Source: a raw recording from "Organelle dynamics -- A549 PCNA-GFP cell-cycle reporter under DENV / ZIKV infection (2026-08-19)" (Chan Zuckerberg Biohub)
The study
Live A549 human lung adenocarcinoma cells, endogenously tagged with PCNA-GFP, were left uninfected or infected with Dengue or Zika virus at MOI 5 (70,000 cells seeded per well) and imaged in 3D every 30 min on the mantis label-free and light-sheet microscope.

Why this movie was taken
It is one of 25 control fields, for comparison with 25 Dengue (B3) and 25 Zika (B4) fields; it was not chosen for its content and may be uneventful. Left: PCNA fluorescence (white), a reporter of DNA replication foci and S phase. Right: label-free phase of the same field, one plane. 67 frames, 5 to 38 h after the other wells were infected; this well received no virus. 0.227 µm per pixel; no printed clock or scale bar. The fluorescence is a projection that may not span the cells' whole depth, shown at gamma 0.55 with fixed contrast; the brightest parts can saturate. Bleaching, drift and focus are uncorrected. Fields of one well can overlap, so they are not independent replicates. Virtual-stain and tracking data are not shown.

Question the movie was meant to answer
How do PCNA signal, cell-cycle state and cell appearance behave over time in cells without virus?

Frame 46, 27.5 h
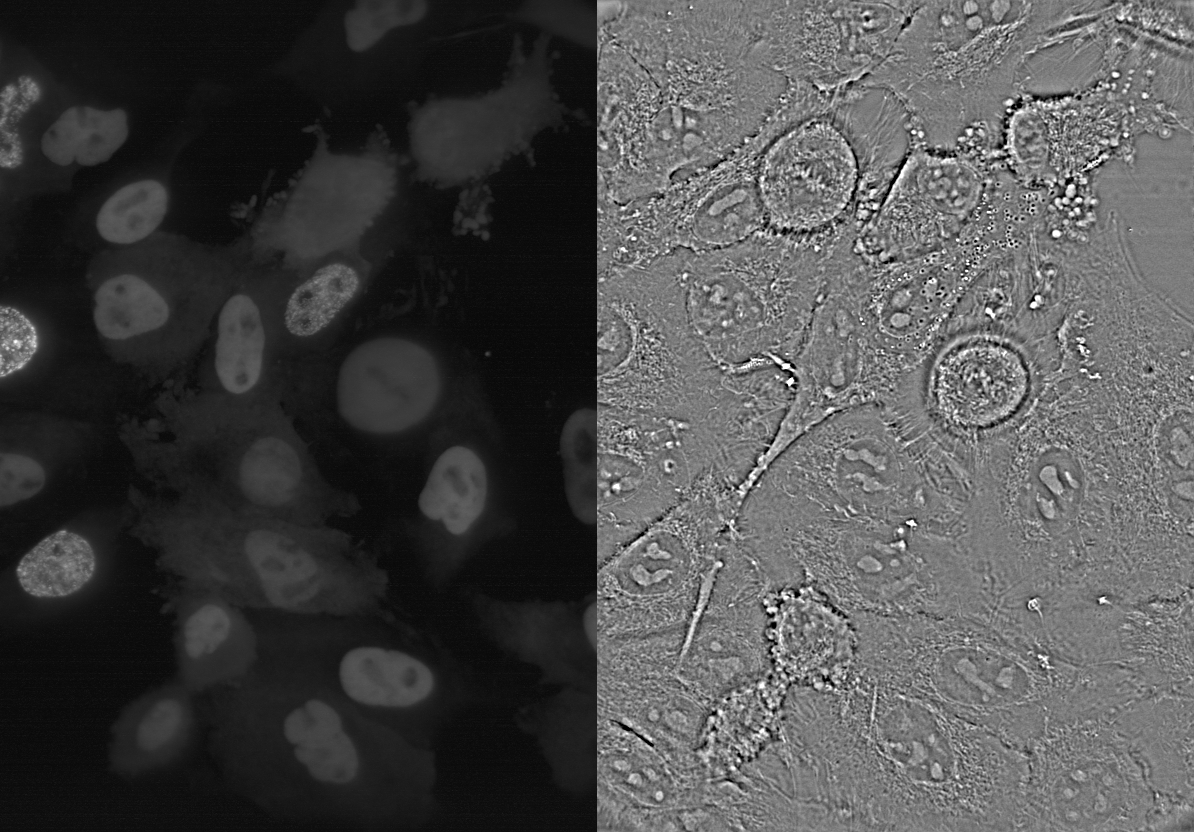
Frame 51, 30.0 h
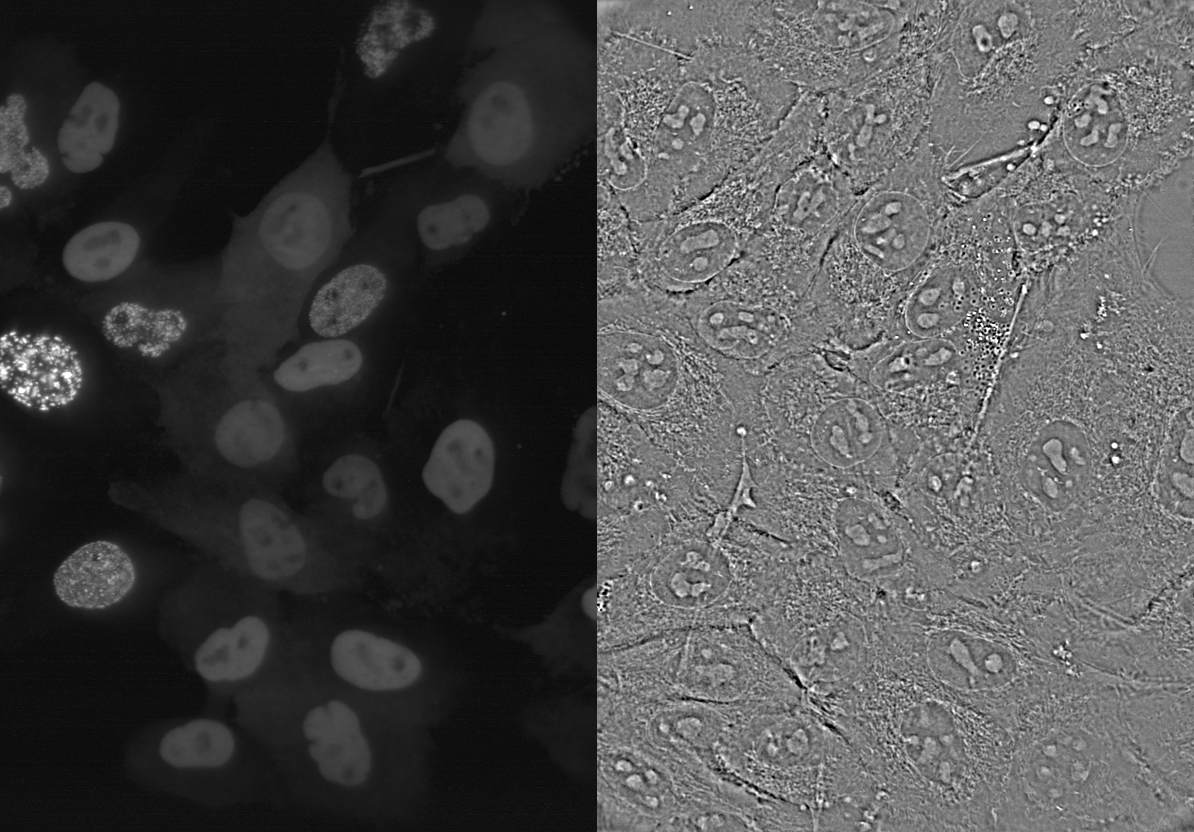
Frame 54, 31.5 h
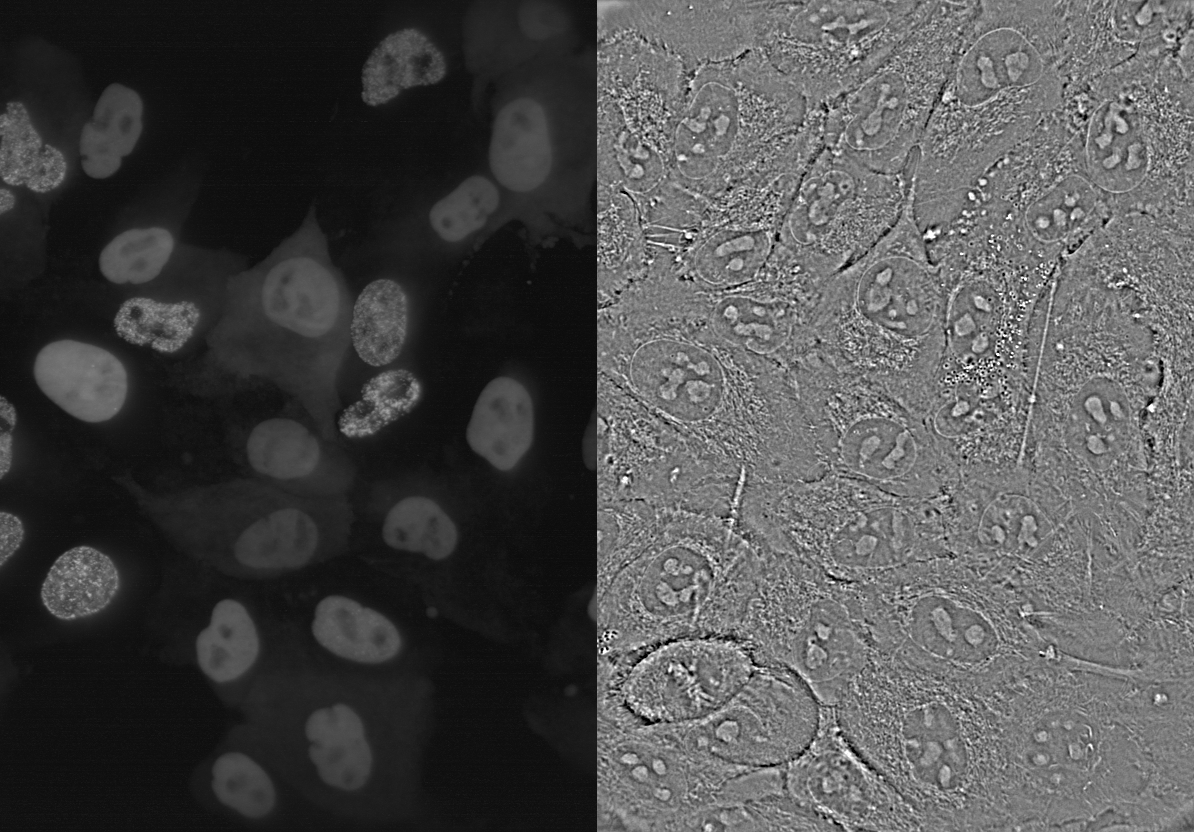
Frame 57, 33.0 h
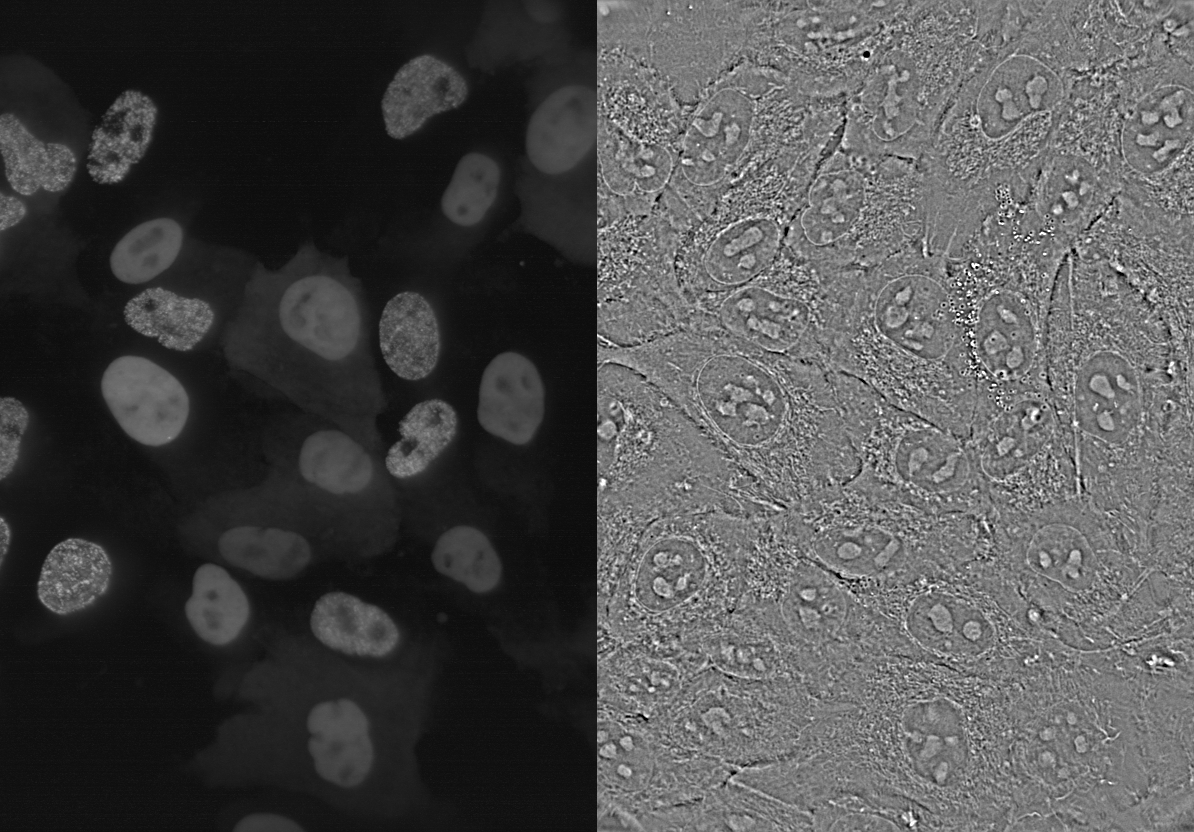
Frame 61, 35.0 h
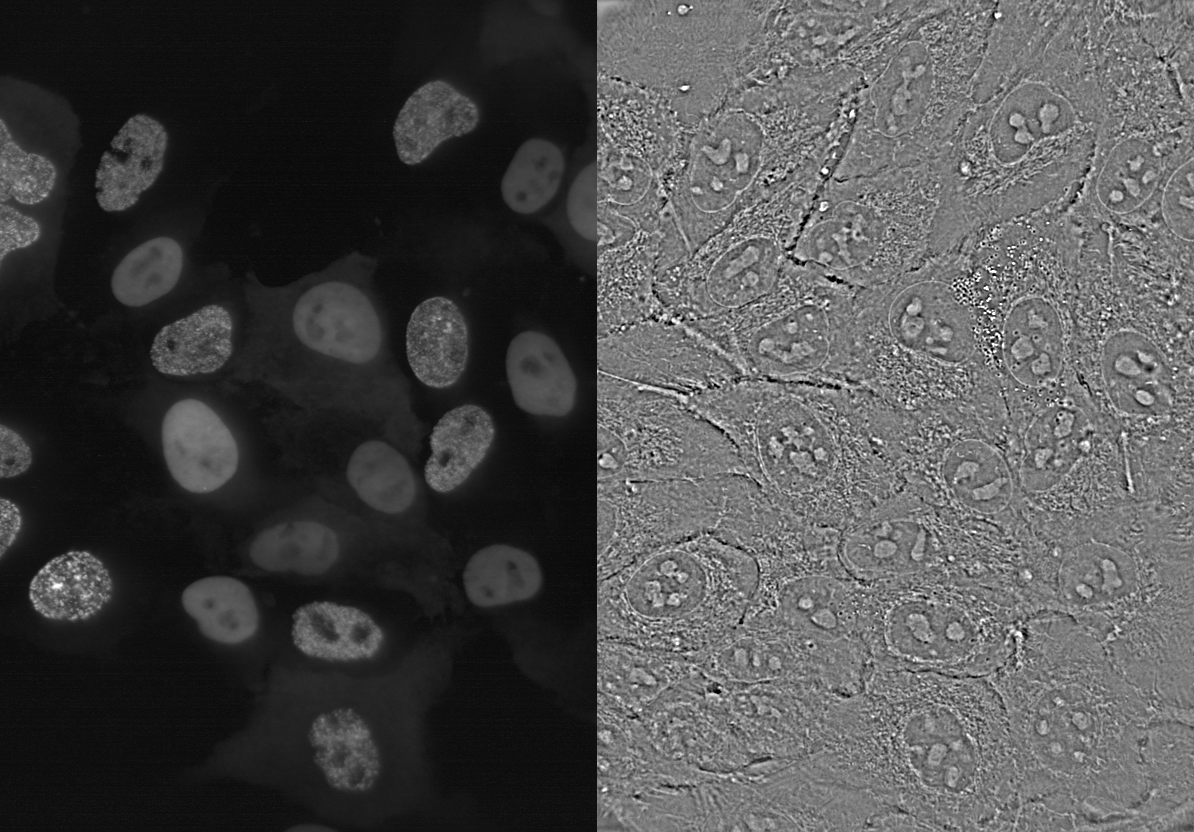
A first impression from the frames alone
A straight strand seems to join two daughters for about six hours after cleavage, across the crowded sheet. Frames: from about 29.5 to 34 h, phase shows one straight, thin line. At 31, 32, 33 and 34 h its ends point at these two daughter nuclei, and it lengthens to roughly two or three nuclear lengths as they separate. A faint PCNA-bearing line lies there at 29.5-30 h. It is no longer clear by 35 h. The notes do not mention it. Knowledge: cytoplasmic bridges commonly persist for an hour to a few hours, and trapped chromatin can delay abscission. Inference: this may be an unusually long-lived intercellular bridge. The lower daughter's nucleus first re-forms in separate lobes, which would fit a chromatin bridge, but no DNA label tests this. A retraction fibre or shed remnant would look similar.

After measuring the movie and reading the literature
Newly divided lung cells stay tethered for hours
After one cell divided, its two daughters crawled about 90 µm apart while lined up on a thin straight strand carrying a bright bead, probably the normal last link of cell division; it was seen end to end for about 4 hours and may have lasted about 7, within the range of five other divisions looked at.

The deciding tests cannot be run here: there is no midbody, tubulin, membrane or DNA label, and only one phase plane. What follows is one division seen in detail, set beside five hand-picked comparators.

When an animal cell divides, the daughters stay joined by a thin bridge with a dense midbody until abscission cuts it. The first reader saw a straight line between two daughters and suggested an unusually long-lived bridge, possibly holding trapped chromatin.

The line is real. The mother is round at 27.5 h and cleaved by 28.0 h; no line lies there before 29.5 h. It then runs between the two daughters and grows from 31 to 57 µm while their nuclei move from 34 µm apart (29.0 h) to 90 µm apart (34.5 h). It carries a bright bead, and a little PCNA at 29.5-30 h only. Between 34.5 and 35.0 h its upper-middle part disappears and a lower stub persists for about half an hour.

Birth after cleavage, two ends that follow the daughters, a bead, and loss on one side together point to a midbody bridge (inference). A retraction fibre explains these poorly. A chromatin bridge is not excluded, but its only support is a lobed lower nucleus that smooths out by 32.5 h, and the line ends short of both nuclei.

How long it joined the cells is uncertain. It is visible end to end until about 32 h, 4-4.5 h after cleavage. After that the halves stay collinear, but the stretch beside a neighbour's nucleus is faint, the span stops growing although the nuclei still separate, and the bead had already shifted at 31.5 h. Either it held until 34.5-35.0 h, a life of 6.5-7.5 h, or it was cut near 32 h and the pieces stayed in place. Loss of focus in one plane could also make the gap.

Even the longer value is not exceptional among the six clear cases. By eye, beaded strands lasted about 3.5-4.5 h (main movie, cleaved at frame 18), 3-3.5 h (main, frame 45), 4 h and about 7 h (field 0106), and 3.5-4 h (field 0026). Against any general claim, two of six divisions viewed in the main movie show no long strand and one is ambiguous. All fields are from one well and may overlap.

The record does not discuss bridges. The nearest work read, PMC9730121, already links straight, tense bridges and fast daughter migration to delayed abscission in HeLa cells. PMC10908825 treats over 250 min as late in HeLa, so the upper estimate would be late there. What causes the length or the break is untested. This is a good illustration of ordinary late cytokinesis.

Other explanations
1. Bridge already severed at about 32-32.5 h, with collinear remnants lying on neighbours (about 30%, as a variant of the best explanation). For: visible fraction falls and span plateaus while the nuclei still separate. Against: both arms stay collinear with no recoil until 34.5-35.0 h. Not separable with one phase plane.

2. Chromatin bridge delaying abscission (about 5%). For: the lower nucleus re-forms lobed (solidity 0.89 at 29 h, 0.97 by 32.5 h). Against: the line ends short of both nuclei, PCNA in it is faint and gone by 30.5 h, and similar strands follow five other divisions. No DNA label, so not excluded.

3. Retraction fibre or shed debris (about 5%). For: such fibres are common in these fields and the line detector could not tell them apart. Against: two ends track the two daughters, it grows with their separation, carries a bead, and was absent before division.

4. Imaging artefact (<1% for the line itself). It is seen in a single phase plane, not a projection, moves and rotates with the cells, and is absent before 29.5 h. But the single plane could create the apparent gap after 32 h by losing focus, and a 2D view could make a line pass over rather than attach to a cell. The PCNA projection may miss faint signal off its depth range.

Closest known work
NEAREST: PMC9730121 (review; passages read): HeLa bridges are under tension; straight bridges and fast daughter migration go with delayed abscission; dense culture gives short buckled bridges and rapid abscission. Same: straight, stretched bridge between migrating daughters. Differs: other cell line, force measured. Left as new: only one A549 example in a crowded sheet, not a new phenomenon.

PMC10908825 (passages read): abscission in HeLa scored by phase contrast from furrow ingression to membrane cut; a cut comes on average 185 min after an earlier step (from context, membrane after microtubule cut), and >250 min is called later than normal. Same: hours-long bridge visible in phase. Differs: HeLa, microtubule label, 10 min imaging. On that scale a 6.5-7.5 h life would be late, which counts mildly against calling the upper estimate ordinary.

PMC5823655 (passages read): human fibroblasts; normal adherent cells divide in 2-3 h, and delayed bridges after suspension are torn by migration within about 9 h. Same: possible traction-driven break. Differs: suspension-arrested cells lacking midbody proteins.

PMC8699595 (passages read): chromatin bridges can delay abscission for several hours. Differs: no chromatin marker here.

PMC2893098 (abstract and background passages read): centriole movement in cytokinesis; no useful duration found.

PMC3909275 (abstract only, not opened): septin-driven bridge elongation.

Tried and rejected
An automated straight-line detector found the known bridge early (peak 38-40 at 29.5-31 h against a frame 99.9th percentile near 23) but only weakly later (24-32 at 31.5-35 h), and it also found many fibres and cell edges, so its linked tracks were not used to count bridges; bridges were followed by eye. Late PCNA measurements on the line (after 32 h) were discarded because bright nuclei lie beside it. A bar at lower left of the main movie (frames 44-54) was excluded because its parent division could not be assigned; if it is a bridge, the count changes. Abscission timing searches found no A549 value; absence from these searches is weak evidence. Infected wells were not checked because they do not test this claim.

